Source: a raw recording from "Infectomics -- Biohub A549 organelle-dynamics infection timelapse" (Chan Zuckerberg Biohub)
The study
The archive films live A549 human lung adenocarcinoma cells carrying fluorescent organelle reporters and a viral-infection sensor, uninfected or infected with Zika or Dengue virus, on a combined label-free and light-sheet microscope. With this marker, nine uninfected fields (well A1) and nine Zika fields (MOI 5, well B1) were filmed.

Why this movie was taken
It is one field of the uninfected control; no virus or vehicle was added. Top panel: light-sheet fluorescence, green = SEC61B (endoplasmic reticulum), magenta = mCherry infection sensor. From general knowledge, not the record, such sensors are anchored in the ER and move into the nucleus when the viral protease cuts them. Bottom panel: label-free phase of the same field, one plane. 55 frames, 30 min apart, about 3 to 30 h after the other wells were infected; 0.186 µm per pixel. Frames 1-2, 25, 28 and 39 are empty and black. The fluorescence is a projection that may not span the whole cell depth, with gamma 0.7 and fixed contrast; bright parts can saturate. Bleaching, drift and focus are uncorrected. Fields of a well may overlap. The field was not chosen for any event.

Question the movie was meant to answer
Without virus, how do the ER marker, the sensor's level and location, and the cells' shape and number behave over this period?

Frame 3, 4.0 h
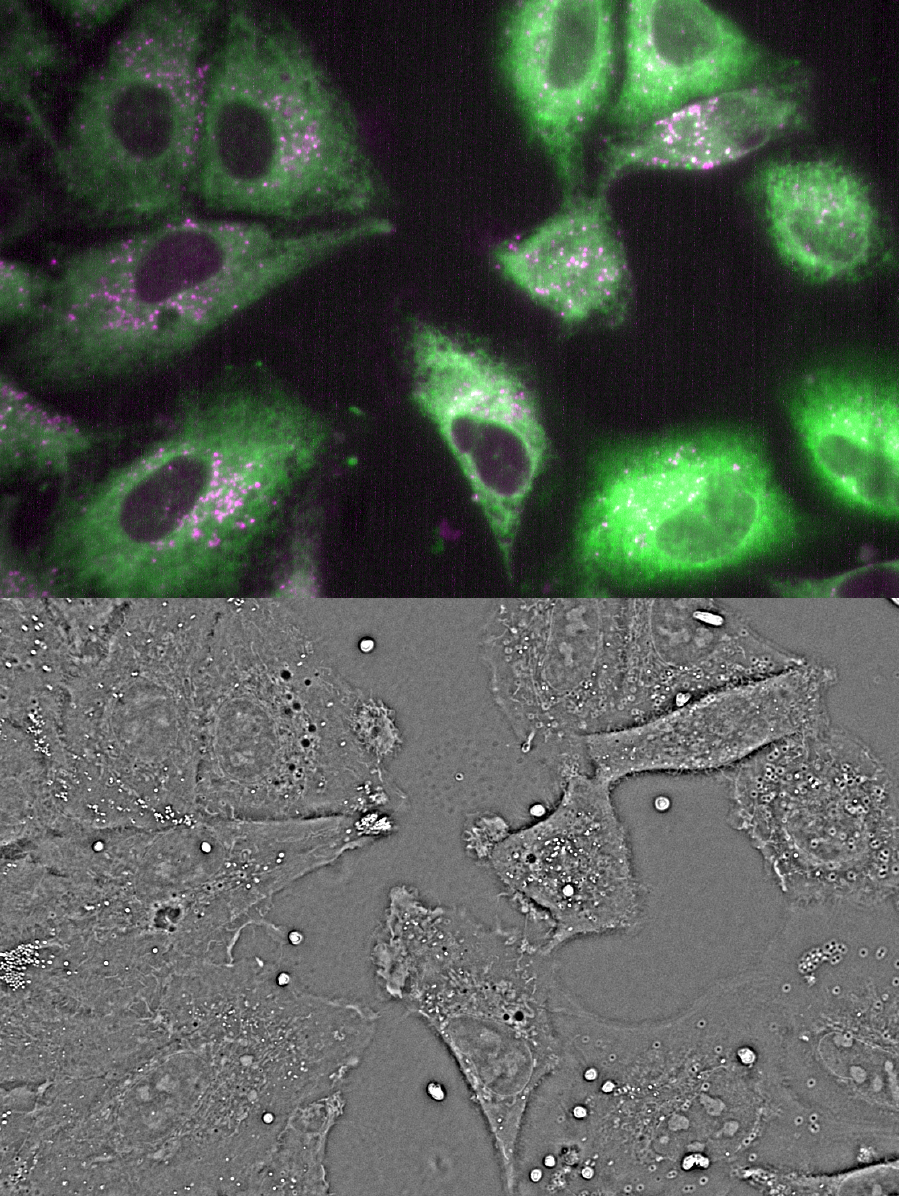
These are A549 lung adenocarcinoma cells, an epithelial tumour line that spreads, crawls and divides on a flat substrate. SEC61B, a subunit of the translocon that passes new proteins into the ER, marks a membrane network continuous with the nuclear envelope. Flaviviruses remodel the ER to replicate, and sensors of this type are generally held there until viral protease releases mCherry to the nucleus. With no virus present, this field should show the baseline of both reporters.

The cells look healthy and interphase: SEC61B fills the cytoplasm, densest around the nucleus, and outlines nuclear rims, while phase shows intact nuclei with nucleoli and no mitotic rounding. SEC61B level differs severalfold between neighbours, probably from uneven reporter expression; haze over the brightest nuclei is likely ER above or below them.

The mCherry sits mostly in perinuclear puncta rather than an ER-like network. These are possibly lysosomes, where mCherry resists degradation, though no marker here tests that. Nuclei carry at most a faint mCherry signal, which could be background, so there is no clear sign of sensor release.

The layer is subconfluent, and the central cell, with a ruffled front and a tapered rear, appears polarised for migration into the open space.

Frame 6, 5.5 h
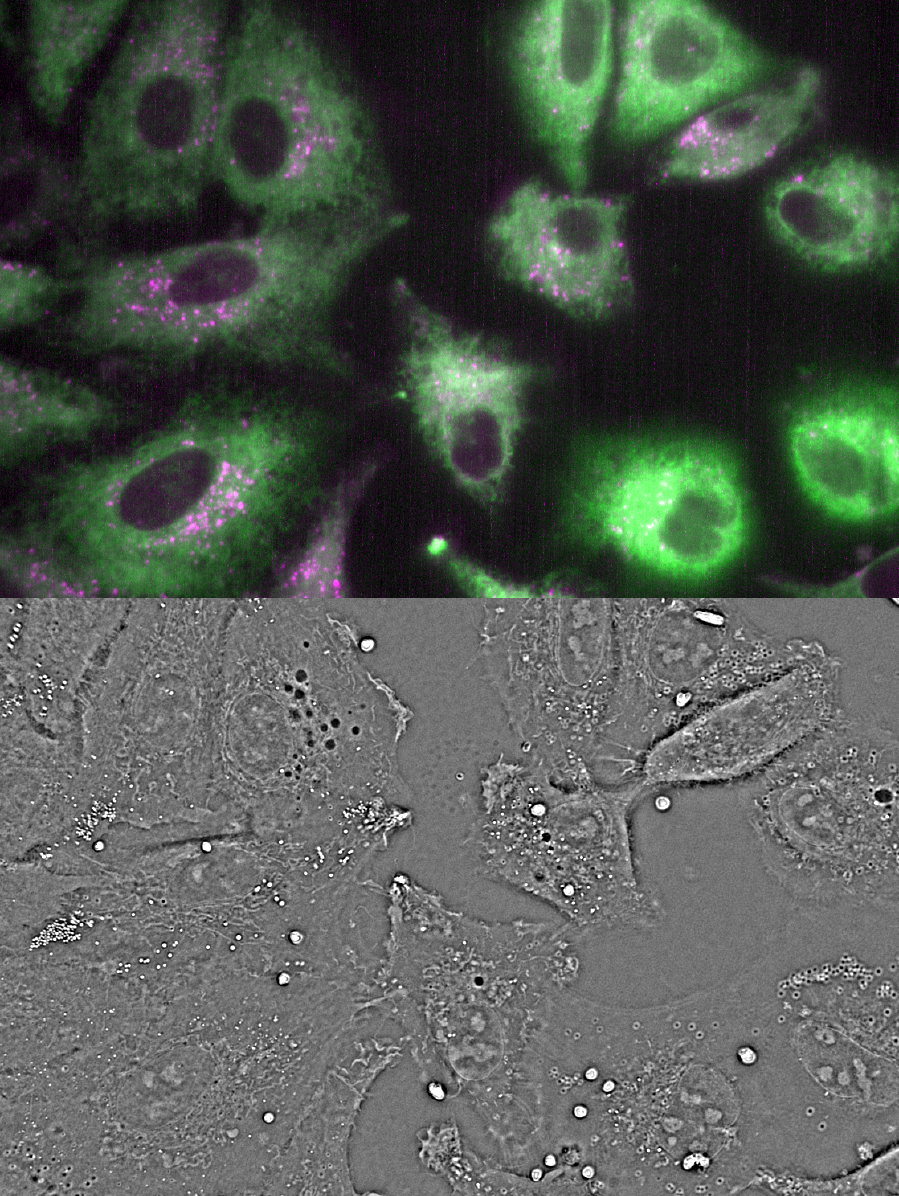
Without virus, the cells are mainly remodelling their edges and contacts, and the ER follows. The central cell has not crawled into the open space as its polarity suggested: it withdrew its tapered rear by 4.5 h, touched the neighbouring group, then sent out a narrow process and a broader lamella, while its nucleus hardly advanced. This looks like actin-driven repolarisation. The spindle-shaped cell pulls in one end, leaving thin strands probably still attached to its neighbour, and another cell pushes a ruffled front in from below.

Round, phase-dark vacuoles multiply in one upper cell of the group. The larger ones exclude SEC61B at 4.5 h, suggesting fluid-filled compartments, possibly macropinosomes. The brightest lower cell rounds its ER outline and its nucleus becomes more deeply indented, probably under cytoskeletal force.

The mCherry stays in perinuclear puncta with no clear nuclear rise, and no cell divides or dies, so these shape and ER changes occur without evidence of sensor release.

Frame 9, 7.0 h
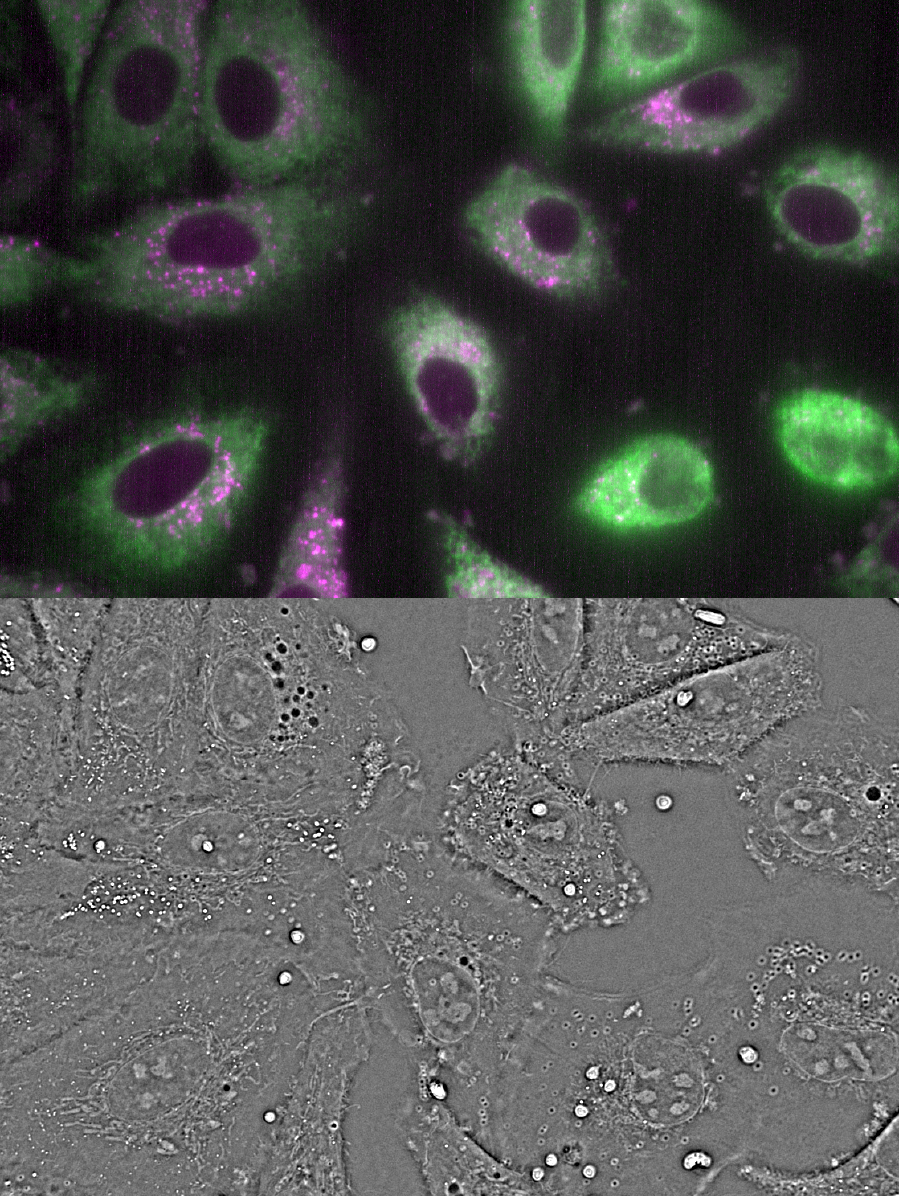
The cells keep moving and remodelling without dividing or dying. The central cell now does advance its nucleus, mostly after 6.5 h, after withdrawing its narrow process and keeping a broad, flat lamella toward the group, so the body is probably catching up with the lamella by actomyosin contraction. Its upper neighbour loses the strands linking it to the spindle-shaped cell, compacts while probing sideways, then respreads into a ragged polygon by 7.0 h; the spindle-shaped cell broadens too.

SEC61B appears to retreat from the cell margins and nuclei look darker and crisper, yet phase shows the same cells still spread, so the optical section has probably shifted rather than the ER collapsed. This also weakens my earlier reading of ER rounding and nuclear indentation in the brightest cell: the notch is largely gone by 6.0 h, so it may have depended on focal height.

The mCherry remains in perinuclear puncta. Nuclear tint stands out slightly more as SEC61B haze falls, without clear evidence of sensor release.

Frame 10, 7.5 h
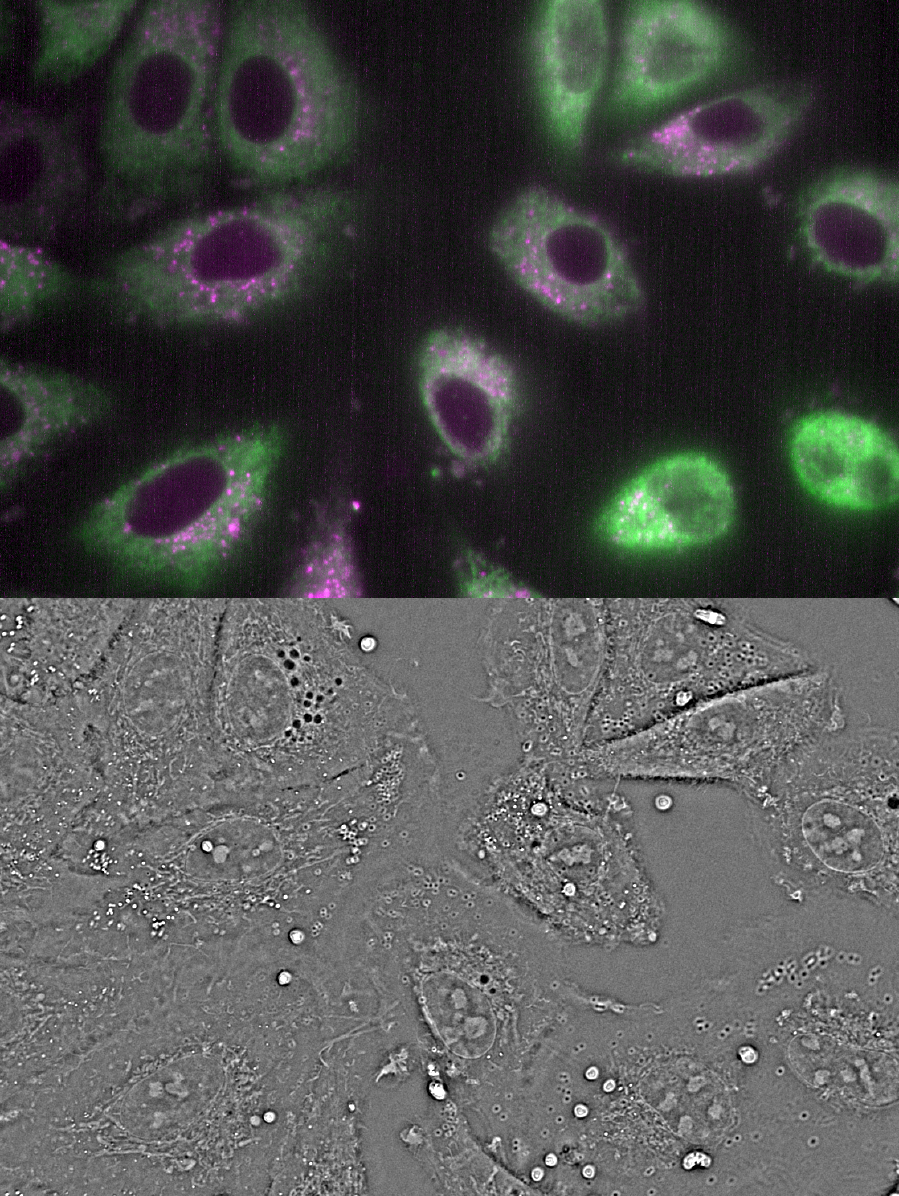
The layer mostly holds its state over this half hour: the cells adjust edges and contacts, but none divides or dies. Nearly all nuclei shift together by about 3-5 µm in both panels, opposite to the shift of the half hour before, so this is field drift rather than crawling. Measured against its neighbours, the central nucleus keeps most of the advance it made by 7.0 h, about 4 µm, which supports real forward movement of the cell body.

SEC61B and mCherry recede from the process of the narrow cell at the lower edge and leave a bright mCherry spot ahead of them. Phase, however, still shows the thin margin of that process running past the spot, so this looks more like the optical section losing a flat process than like retraction or a shed fragment. The central cell keeps its broad lamella, and the vacuoles in the upper-left cell persist, so they are not a brief burst of fluid uptake that clears within minutes.

Sensor mCherry stays in perinuclear puncta, with no convincing rise in nuclei.

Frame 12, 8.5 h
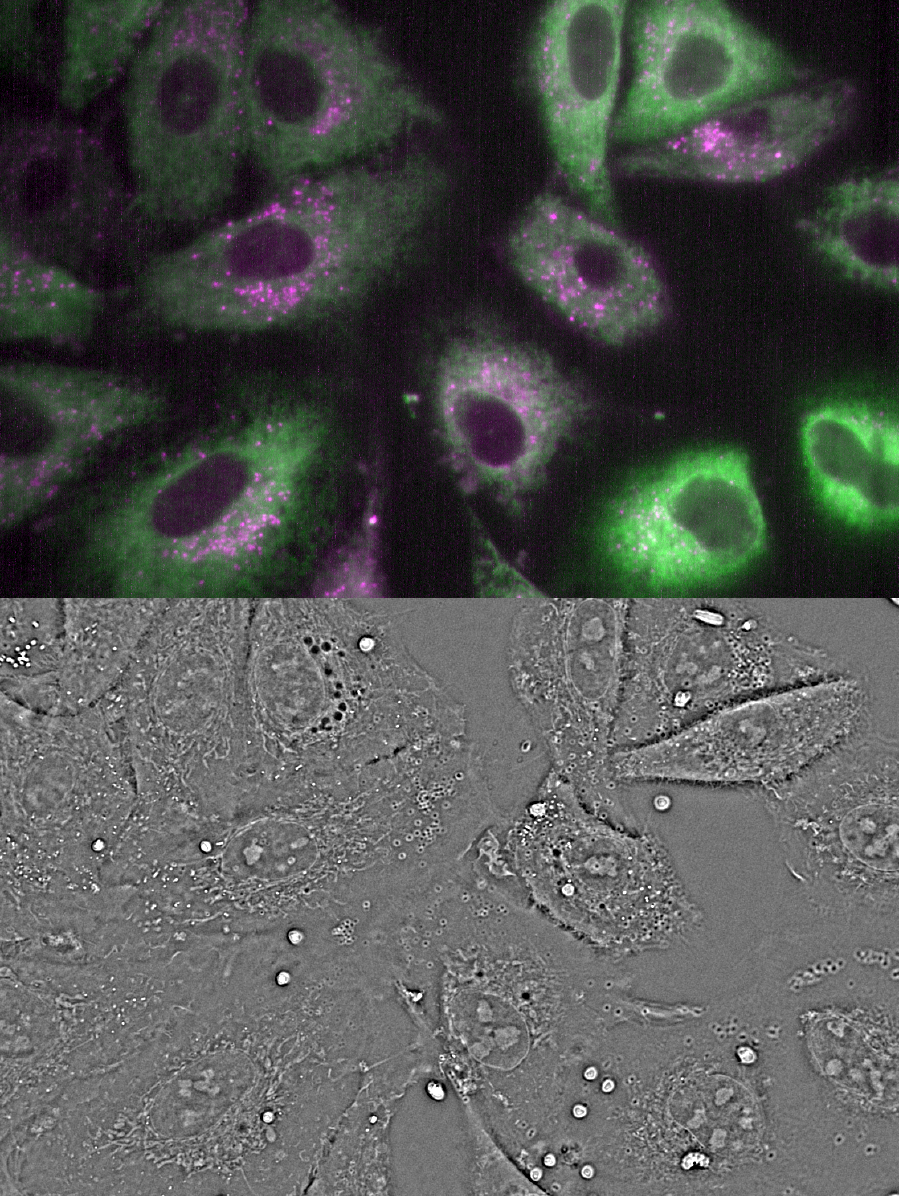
The layer is still interphase, rearranging edges and contacts without division or death. The polygonal cell between the central cell and the spindle-shaped one pushed out a ruffled protrusion at its lower tip by 8.0 h, then lost it by 8.5 h while ruffling on its opposite side, probably short-lived actin protrusions that failed to hold adhesion. Its elongated upper neighbour now extends an SEC61B-filled tail to meet it.

SEC61B again reaches outward as a lacy fringe and outlines notched or lobed nuclei, probably because the optical section sits lower, though the central cell may also be respreading.

Nuclei shift together by another 4-5 µm by 8.0 h. The small particles that stay put do not make this collective crawling: the same particles recur at the same places in other fields and another well, so they belong to the optical path, and the common shift is again field drift. The narrow cell's thin process, with its mCherry spot along it, now shows in fluorescence too.

Sensor mCherry remains punctate, without a convincing nuclear rise.

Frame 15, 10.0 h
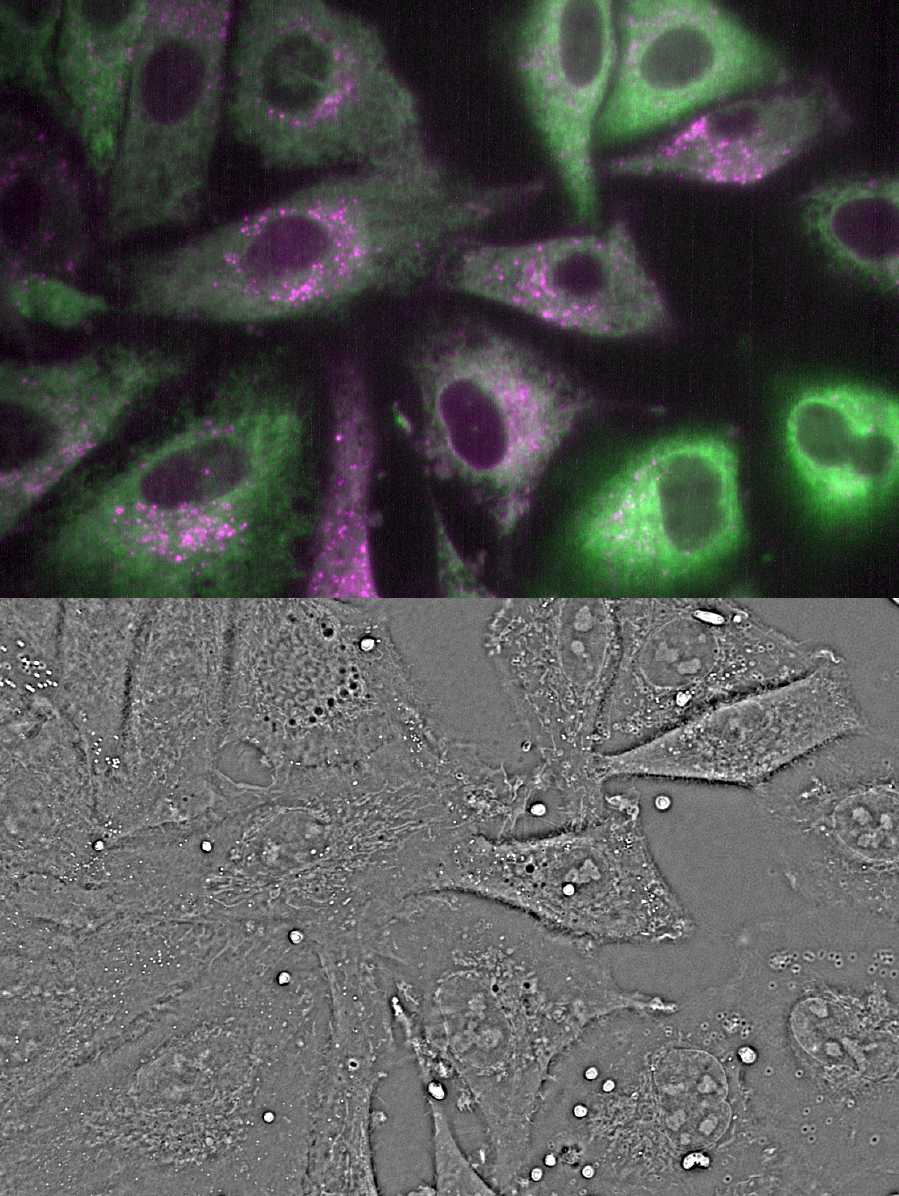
The cells are exchanging contacts. The polygonal cell, which had been probing without holding adhesion, stretches from 9.0 h toward the left-hand group and becomes a wedge, while its link to the elongated upper neighbour thins to a few strands by 9.5 h and is mostly gone by 10.0 h. Whether this tip will hold is not yet clear. The large cell of that group sends an SEC61B-filled process toward it, and the mCherry-rich narrow cell pushes steadily up between the central cell and its left neighbour. The central cell's edges become concave between pointed attachments, suggesting contractile tension between adhesions.

In the vacuolated cell, SEC61B strands cross the nucleus at 10.0 h and phase no longer resolves nucleoli. This could be nuclear envelope folding, ER above or below the nucleus, or early prophase; later frames must decide.

Sensor puncta gather on one side of the nucleus in the central and lower-left cells, perhaps by microtubule transport, with no convincing nuclear release.

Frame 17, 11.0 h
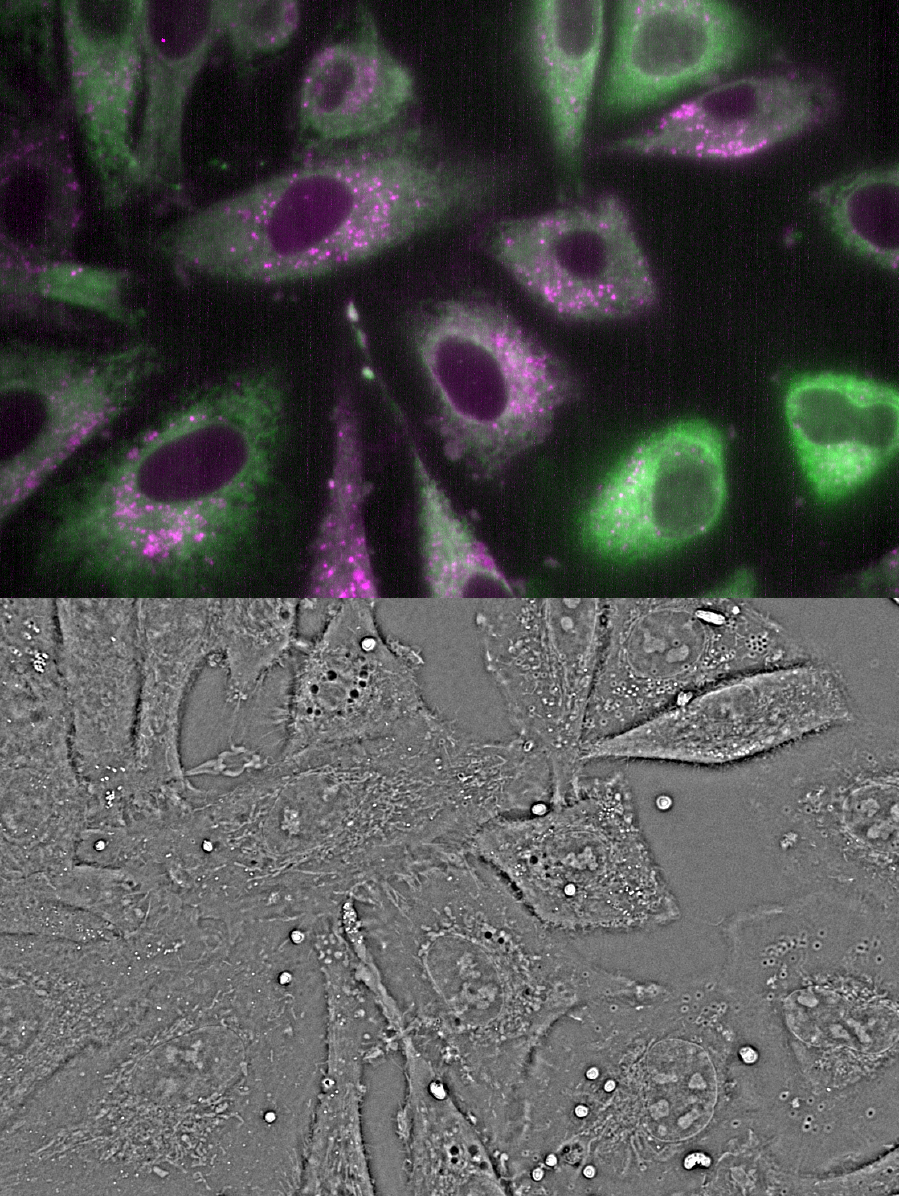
The vacuolated cell has divided, the first division seen here, which makes mitotic entry the best reading of its unusual nucleus at 10.0 h. By 10.5 h it had rounded and pinched into a dumbbell, as expected of an actomyosin furrow. By 11.0 h its daughters are respreading, and the lower one shows an SEC61B rim around a small nucleus, so its envelope has largely re-formed. That daughter seems to have inherited most of the vacuoles, though its sibling is cut off by the field edge. The baseline therefore includes proliferation.

From the lower edge, a cell drives a thin process tipped with SEC61B- and mCherry-rich swellings up beside the narrow cell, and its body and nucleus follow, suggesting directed migration. The polygonal cell withdraws its left tip, so that extension did not hold.

Several nuclei show mCherry more uniformly as SEC61B haze clears, probably a focal change rather than sensor release; puncta persist.

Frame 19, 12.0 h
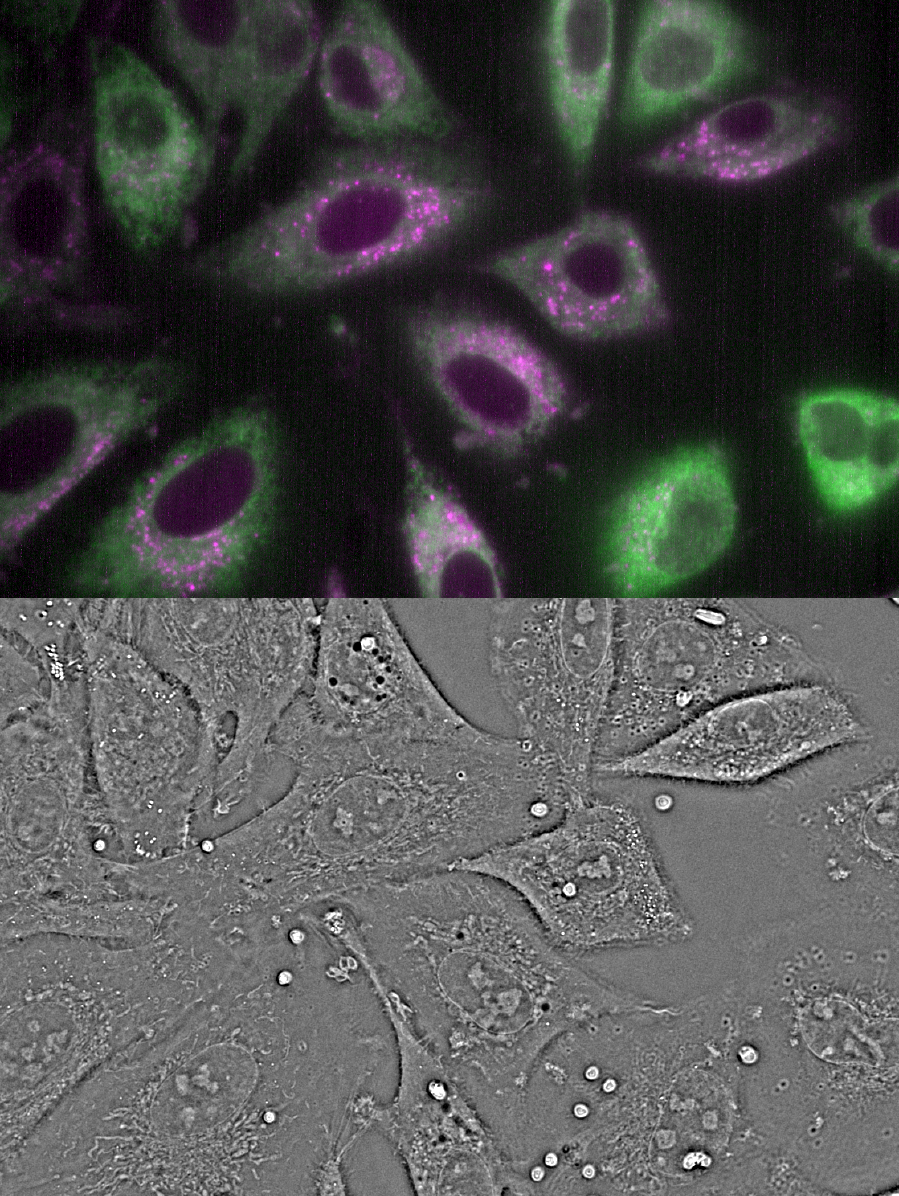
The cells are trading protrusion for retraction, with no new division completed. The mCherry-rich narrow cell, which had pushed steadily upward, reverses: its process thins by 11.5 h and has mostly left the field by 12.0 h, probably through adhesion loss and actomyosin pull. Its neighbour keeps its process tip anchored in phase while the SEC61B swellings fade, through emptying or a focal change; its nucleus edges forward as most others shift the opposite way, supporting real migration. The large cell of the left-hand group also moves its nucleus beyond the shared shift, toward the side where its puncta gather.

At upper left, an elongated SEC61B-rich cell moves in and shortens into an oval. Its nucleus is veiled by SEC61B and phase does not resolve nucleoli, so pre-mitotic rounding is possible, but so is simple contraction. The vacuolated daughter has respread into a broad triangle with its vacuoles retained.

The polygonal cell re-extends its left tip, so that protrusion is being repeatedly tested. Sensor mCherry remains punctate, with no convincing nuclear rise.

